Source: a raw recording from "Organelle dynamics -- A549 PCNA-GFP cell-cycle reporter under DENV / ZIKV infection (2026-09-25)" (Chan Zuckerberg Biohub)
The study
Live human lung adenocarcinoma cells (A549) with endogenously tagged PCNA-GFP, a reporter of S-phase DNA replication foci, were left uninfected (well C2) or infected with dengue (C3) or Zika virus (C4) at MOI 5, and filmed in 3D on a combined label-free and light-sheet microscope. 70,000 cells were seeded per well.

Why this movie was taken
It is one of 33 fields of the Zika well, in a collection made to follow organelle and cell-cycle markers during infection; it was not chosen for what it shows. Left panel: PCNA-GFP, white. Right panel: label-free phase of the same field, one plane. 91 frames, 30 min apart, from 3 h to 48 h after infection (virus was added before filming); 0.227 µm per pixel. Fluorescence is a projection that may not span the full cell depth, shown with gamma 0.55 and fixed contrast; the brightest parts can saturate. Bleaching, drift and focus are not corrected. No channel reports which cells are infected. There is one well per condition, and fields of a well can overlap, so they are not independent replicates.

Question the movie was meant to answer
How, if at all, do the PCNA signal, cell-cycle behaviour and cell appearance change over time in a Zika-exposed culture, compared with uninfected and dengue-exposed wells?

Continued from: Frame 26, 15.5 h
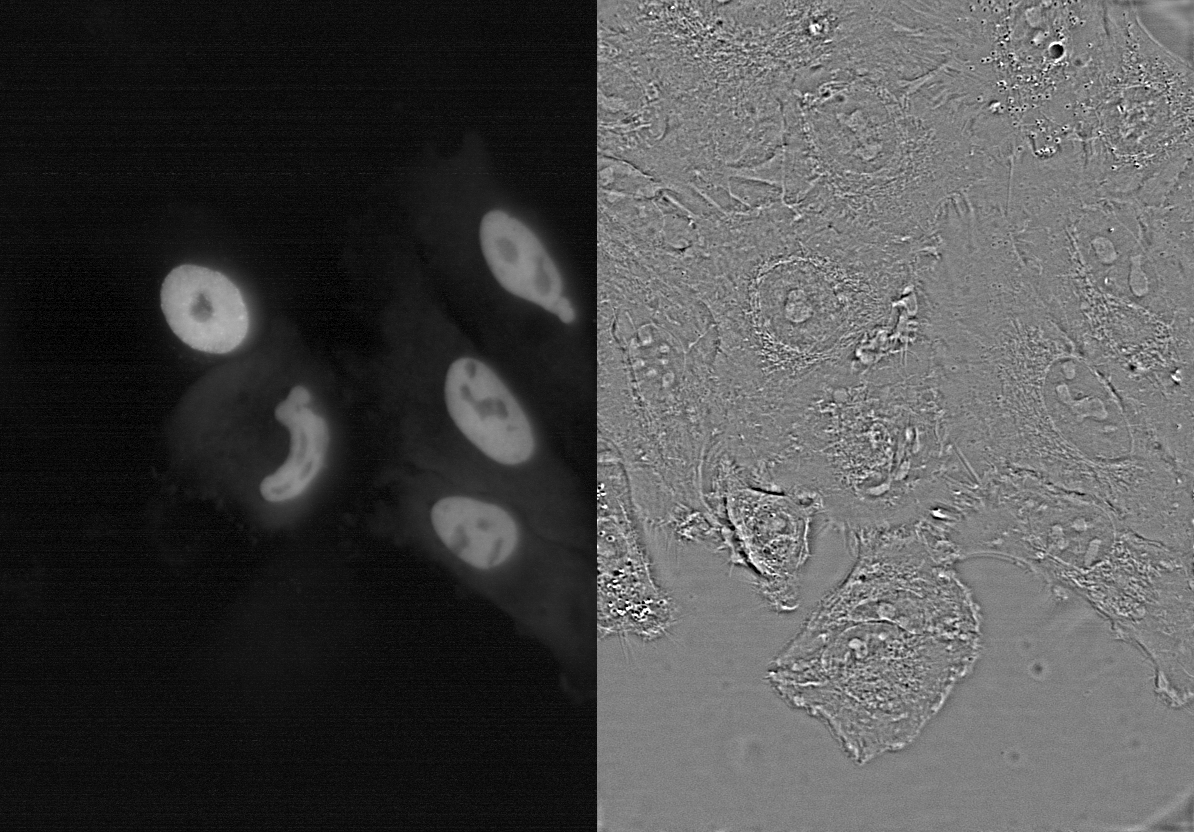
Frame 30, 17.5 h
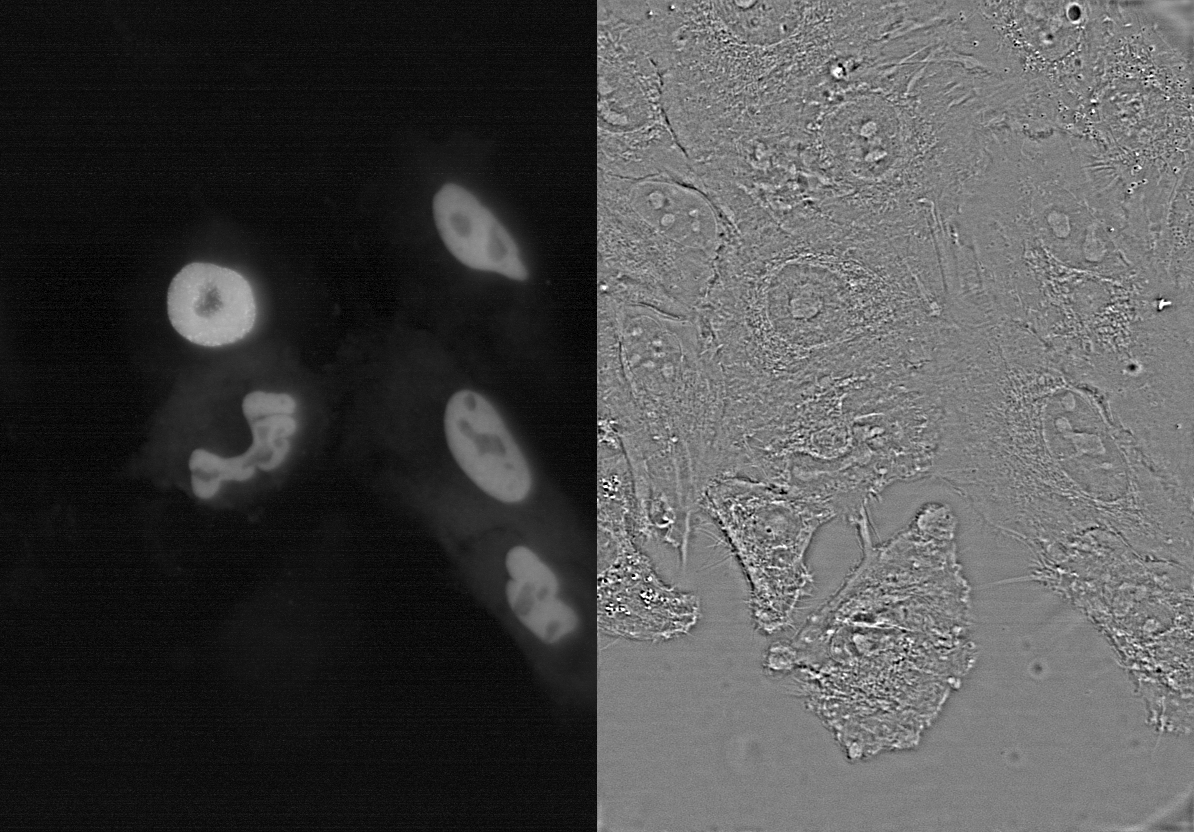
The left daughter's nucleus is being remodelled from a crescent into connected lobes. Constrictions deepen from 16 h, and by 17.5 h a horseshoe with a narrow bridge and a forked end wraps the granular organelle mass. Nuclear PCNA remains smooth and well retained, so this looks like sustained cytoskeletal squeezing of a largely intact envelope rather than apoptotic fragmentation. Its sister's nucleus, at the lower right, elongates by 16.5 h and becomes lobed from 17 h as its cell shifts outward. Two affected sisters would fit Zika factories in both cells, but also a shared nuclear weakness inherited through mitosis or pulling during migration; lobed nuclei also occur in the uninfected well. The oval nucleus between the other right-hand cells, in the cell that crawled in early, is unaffected.

The uppermost right-hand nucleus draws its bud back into a tapered tip, so herniation now seems less likely than transient deformation.

The upper-left cell still carries a few faint PCNA specks, mainly at the rim, with no more focal contrast than when its foci dispersed at 13.5 h. It has not divided after 4 h, so G2 is still the simplest reading, with residual replication or repair possible.

The large granular body loses broad neighbour contacts, leaving thin tethers and knobbly corners, consistent with renewed contraction.

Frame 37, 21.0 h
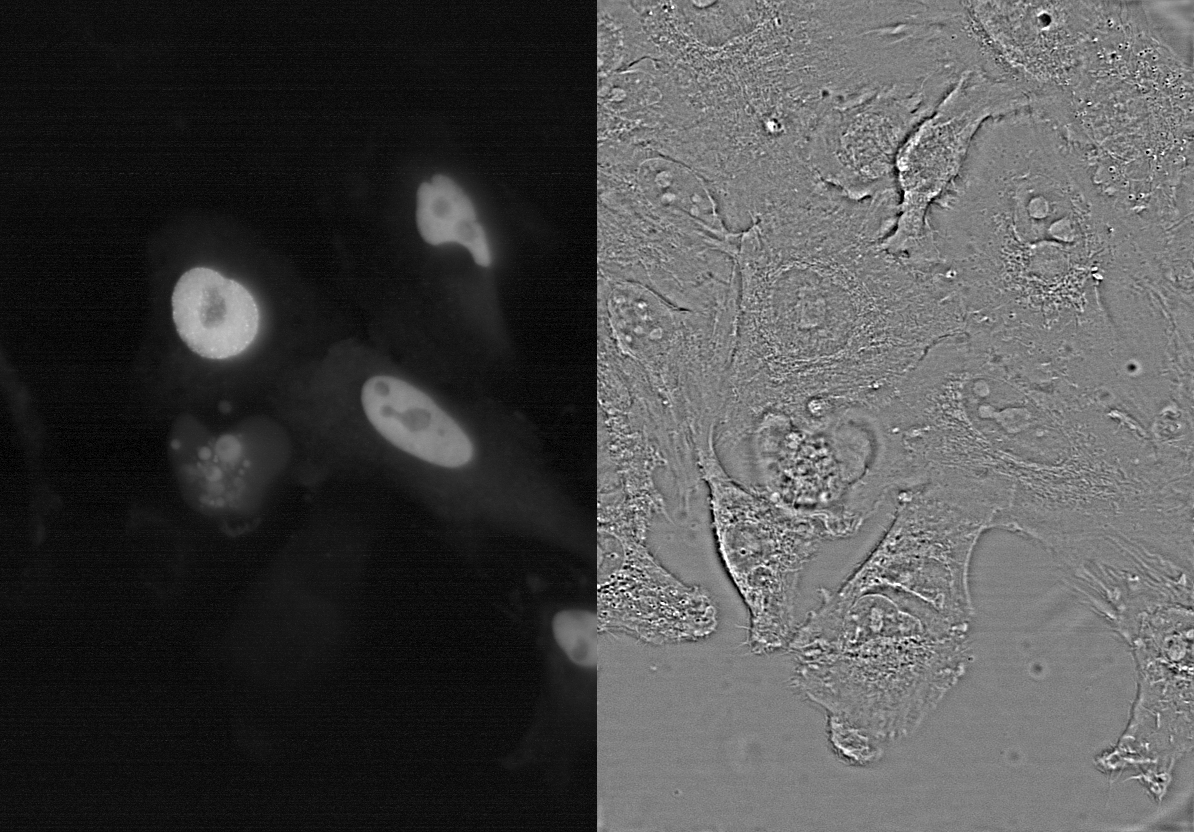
The left daughter dies about seven hours after its division, very probably by apoptosis. Its lobed nucleus keeps smooth PCNA through 19 h, but by 19.5 h the cell has collapsed into a knobbly ball around a crumpled nucleus, and by 20 to 20.5 h PCNA lies in scattered globules, as expected when caspases dismantle cortex and nucleus. By 21 h smooth, dimly PCNA-filled balloons surround the granular remnant, suggesting swelling as the plasma membrane fails (secondary necrosis). Nuclear deformation came first, so a Zika-driven sequence is plausible, but mitotic damage could also do this.

Its sister's nucleus, at the lower right, loses most of its lobing by 19.5 h and keeps only a shallow notch as its cell shifts to the field edge, so strong lobing is reversible. The uppermost right-hand nucleus becomes notched and tailed around a granular mass, so my "transient deformation" reading was too mild. The oval nucleus remains normal.

The flat, PCNA-poor cell above retracts from 20 h into a narrow strip, probably through stress or early death; mitotic rounding fits less well. The upper-left cell's specks sharpen slightly from 20.5 h, without division, so delayed G2, late repair or stalled replication remain possible.

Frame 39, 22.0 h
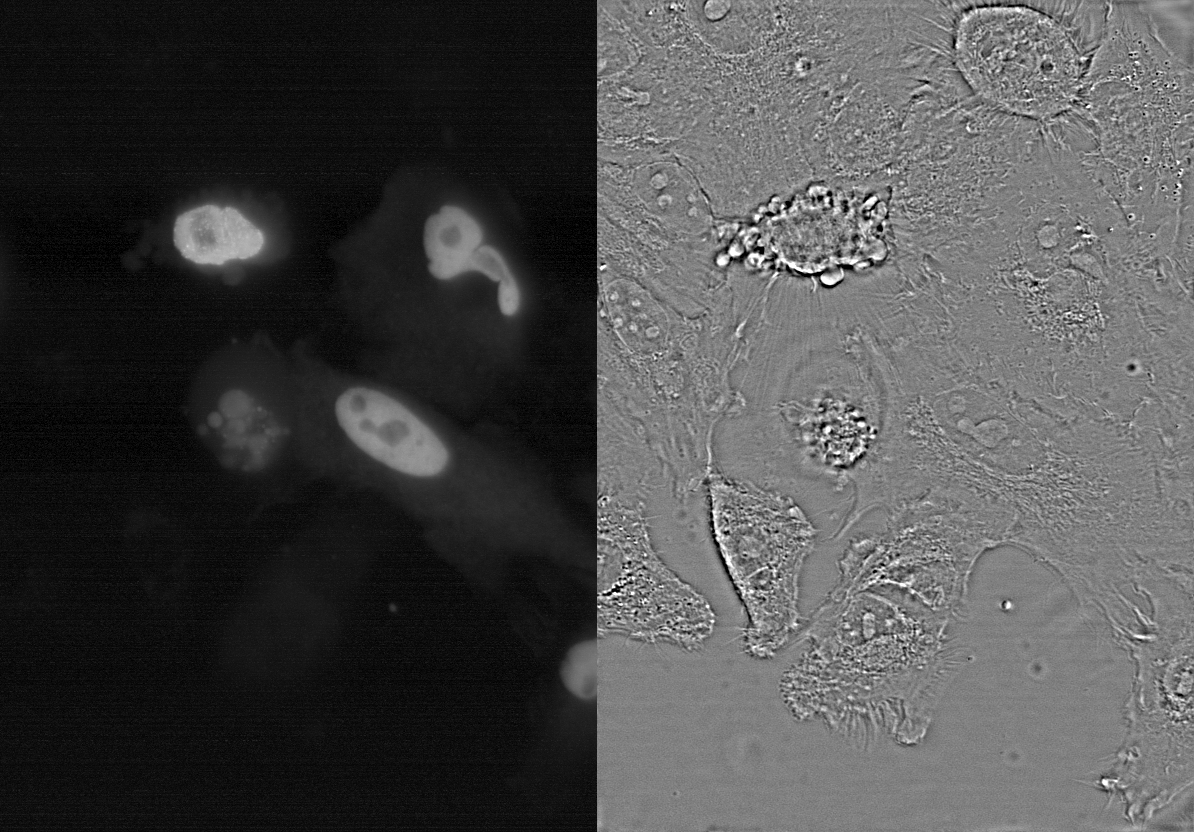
The upper-left cell collapses abruptly, very probably into apoptosis. It is still flat with a rounded nucleus at 21.5 h, but by 22 h it has contracted into a body studded with blebs, some holding faint PCNA, and has left retraction fibres behind. Its nucleus is smaller and crinkled yet still bounded, retaining PCNA specks and a nucleolar gap. This argues against mitosis and fits actomyosin contraction before nuclear breakup. It never divided after losing its foci, so delayed G2 and stalled replication both remain possible, as does a Zika contribution.

The uppermost right-hand nucleus stretches its tail into a narrow-necked chain ending in a bulb, beside the granular mass. Its PCNA stays smooth, so it is being deformed rather than fragmented.

The dead daughter's balloons merge or give way to one dimmer halo, consistent with continued swelling and leakage. The PCNA-poor cell that had retracted is flat again by 21.5 h, so my early-death reading was wrong. Another PCNA-poor cell at the upper right rounds up on radial retraction fibres, possibly for mitosis.

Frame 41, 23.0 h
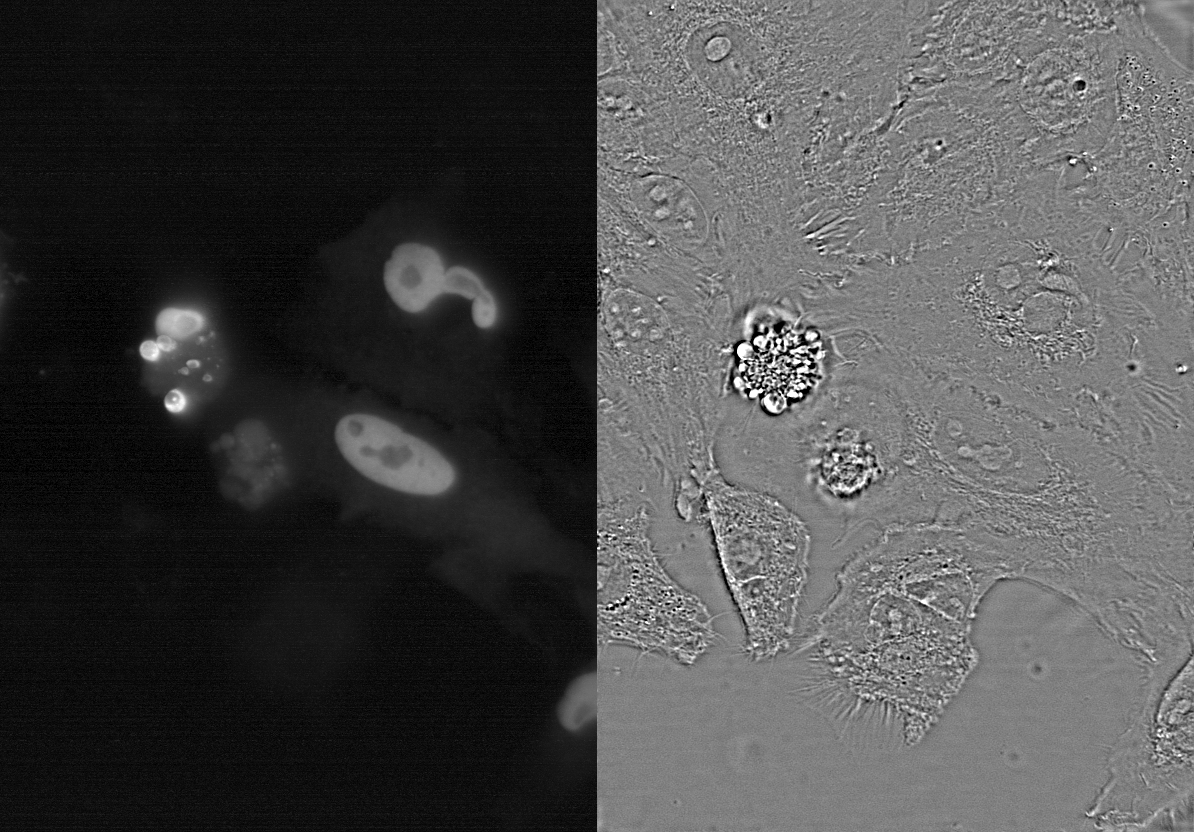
The upper-left cell completes apoptotic breakup. Its bounded nucleus gives way within 30 minutes to strongly PCNA-filled globules, some with bright rims, and by 23 h the cell has drawn into a compact, blebbed ball. Surface blebbing preceded nuclear breakup, the order expected when caspase-activated contraction pulls on a weakened lamina. Bright globules probably reflect compaction, not new PCNA, and may saturate. The cell never divided, so its earlier S-phase exit remains unresolved, as does any Zika contribution.

The dead daughter loses its surrounding balloon and dims further by 23 h, consistent with membrane rupture and leakage.

The rounded PCNA-poor cell gives way to two adjacent bodies by 22.5 h, then two flattened cells with nuclei by 23 h, so it very probably divided. Weak signal therefore need not mean quiescence; low tagged-protein expression fits better here.

The uppermost right-hand nucleus keeps its chain of lobes around a clearer zone ringed by granules. A viral factory or a centrosome–Golgi region could produce this. The oval nucleus stays smooth.

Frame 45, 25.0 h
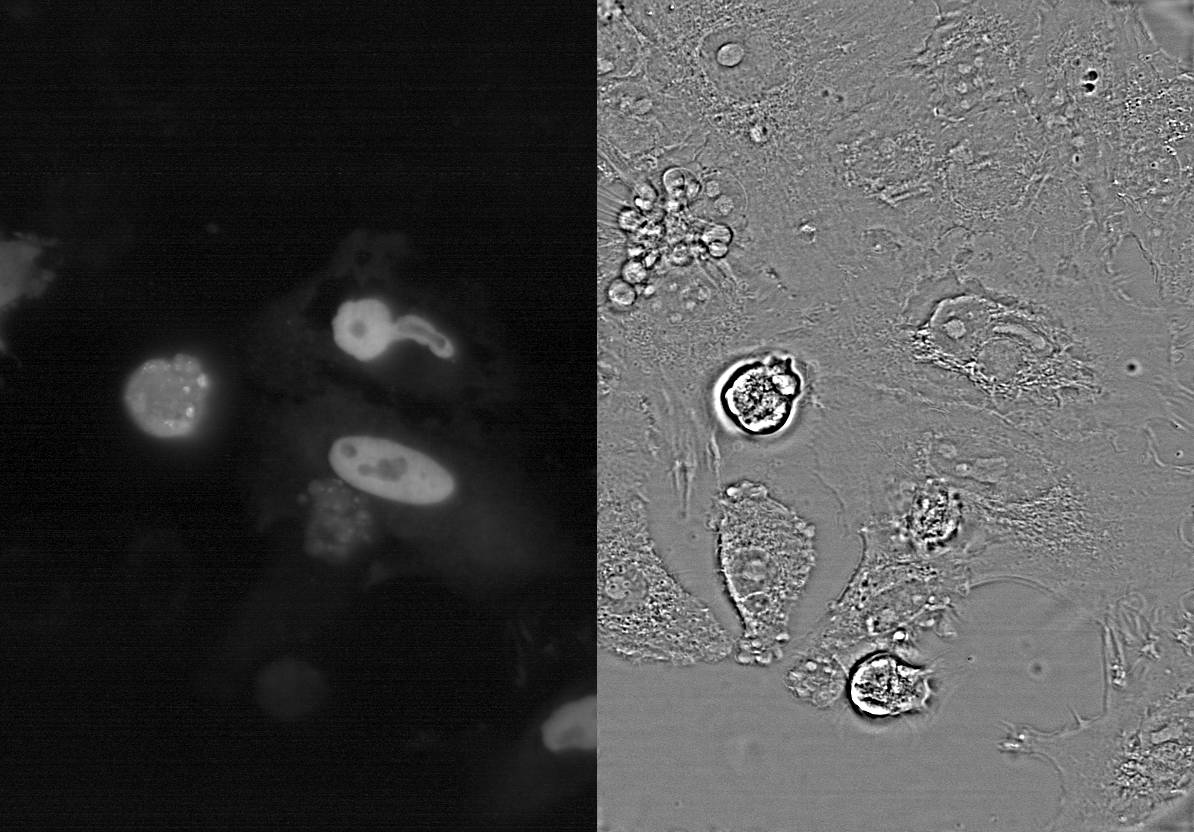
The dead upper-left cell is passing from apoptotic breakup to swelling, probably early secondary necrosis. Its bright PCNA globules dwindle from 23.5 h while the signal spreads, and by 24.5 h a smooth, round body holds diffuse PCNA with small bright remnants. Nuclear fragments are probably leaking into the shared cytoplasm, with the outer membrane still retaining much of the protein.

Two PCNA-poor cells also collapse. A flat cell near the left edge contracts into a cluster of large blebs between 24.5 and 25 h, very probably apoptosis. In the large granular body by the open space, one partner blebs at 24 h, balls up by 24.5 h and is a smooth sphere by 25 h, while the other stays spread with its own nucleus. The body was therefore two apposed cells, not one binucleate cell. Apoptosis fits for the sphere, but mitotic rounding is not excluded. Deaths are accumulating, compatible with Zika damage but unproven without the other wells.

The uppermost right-hand cell draws its granular region inward as its nucleus becomes scalloped and its tail thins, suggesting rising contractility. The oval nucleus stays smooth, with no replication foci.

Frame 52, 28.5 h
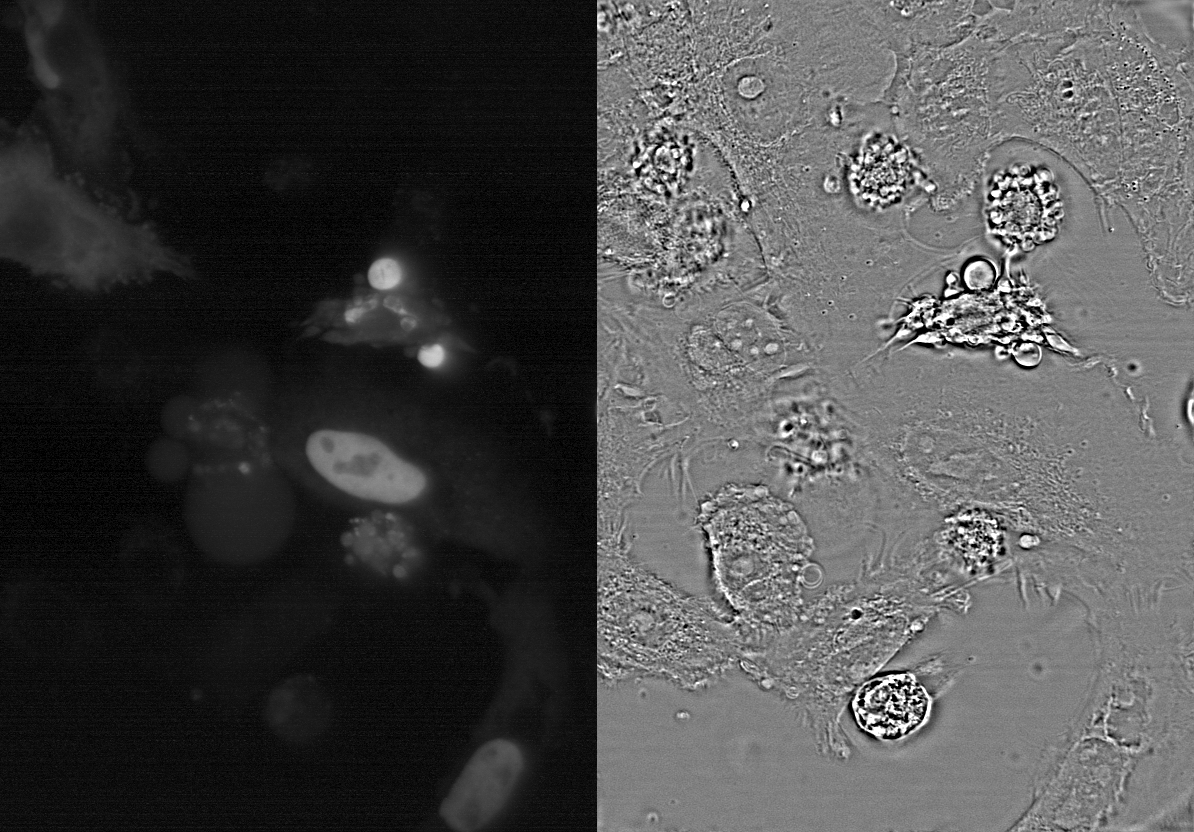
The uppermost right-hand cell dies, very probably by apoptosis. Its lobed nucleus keeps smooth PCNA through 27.5 h, but by 28 h it has broken into bright, rounded fragments, with the brightest near the former nuclear body and tail bulb. By 28.5 h the cell has contracted into a spiky remnant. It is the second cell to die after prolonged nuclear distortion, which strengthens that sequence without proving Zika drives it.

Above it, two adjacent PCNA-poor cells become lacy at their margins from 26.5 h, with rows of clear compartments divided by thin strands, then collapse into blebbed balls by 28 h. One is probably the cell that retracted and re-flattened at 20–21.5 h. Both daughters of the 22.5–23 h division stay spread beside them, so shared inheritance does not explain the synchrony; local stress could. The clear compartments may be vacuoles or perforated, retracting lamella.

The dead upper-left cell inflates into large, faintly PCNA-filled balloons by 27 h, consistent with secondary necrosis.

The sphere by the open space is still round after 3.5 h, so normal mitosis is unlikely; death or mitotic arrest fits. The sister nucleus at the lower right returns fully to view, elongated and smooth without foci, 16 h after its birth. The central oval nucleus still shows no replication foci.

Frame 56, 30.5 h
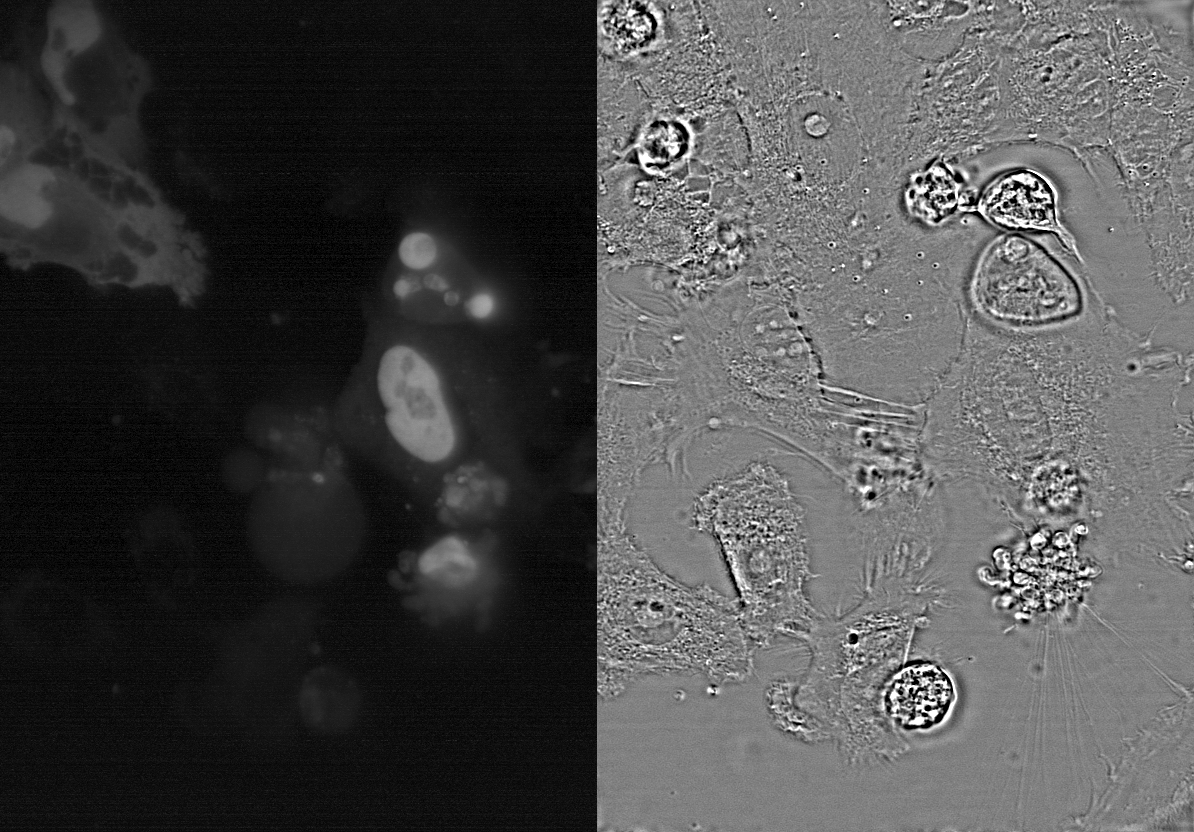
The second daughter of the 12.5 h division, at the lower right, dies, very probably by apoptosis. It narrows while drawing out a long process toward the central cell until 30 h, then within 30 minutes collapses into a heavily blebbed ball near that process's end, leaving taut retraction fibres. Its nucleus is crumpled but still bounded, again suggesting contraction before nuclear breakup. Both daughters have now died, about 7 and 18 h after birth, without visible replication foci. This nucleus was oval beforehand, so marked lobing need not immediately precede death, which weakens the sequence I proposed.

The uppermost right-hand remnant rounds into a smooth-edged body by 29 h and loses phase contrast by 30.5 h. This suggests water entry and secondary necrosis, with PCNA-rich nuclear globules still held inside.

The central nucleus turns and gains a notch by 30 h, so it is no longer wholly unaffected. Smooth PCNA indicates bending without replication foci.

A cell entering at the left has marginal cytoplasmic PCNA interrupted by dark gaps from 29 h, and its nucleus is notched around a rounded cytoplasmic zone. The cell above it has a long curved nucleus wrapped around a PCNA-poor zone. Zika can cause ER-derived vacuoles in other cells (PMC6971992), but thin or perforated cytoplasm could explain the gaps.

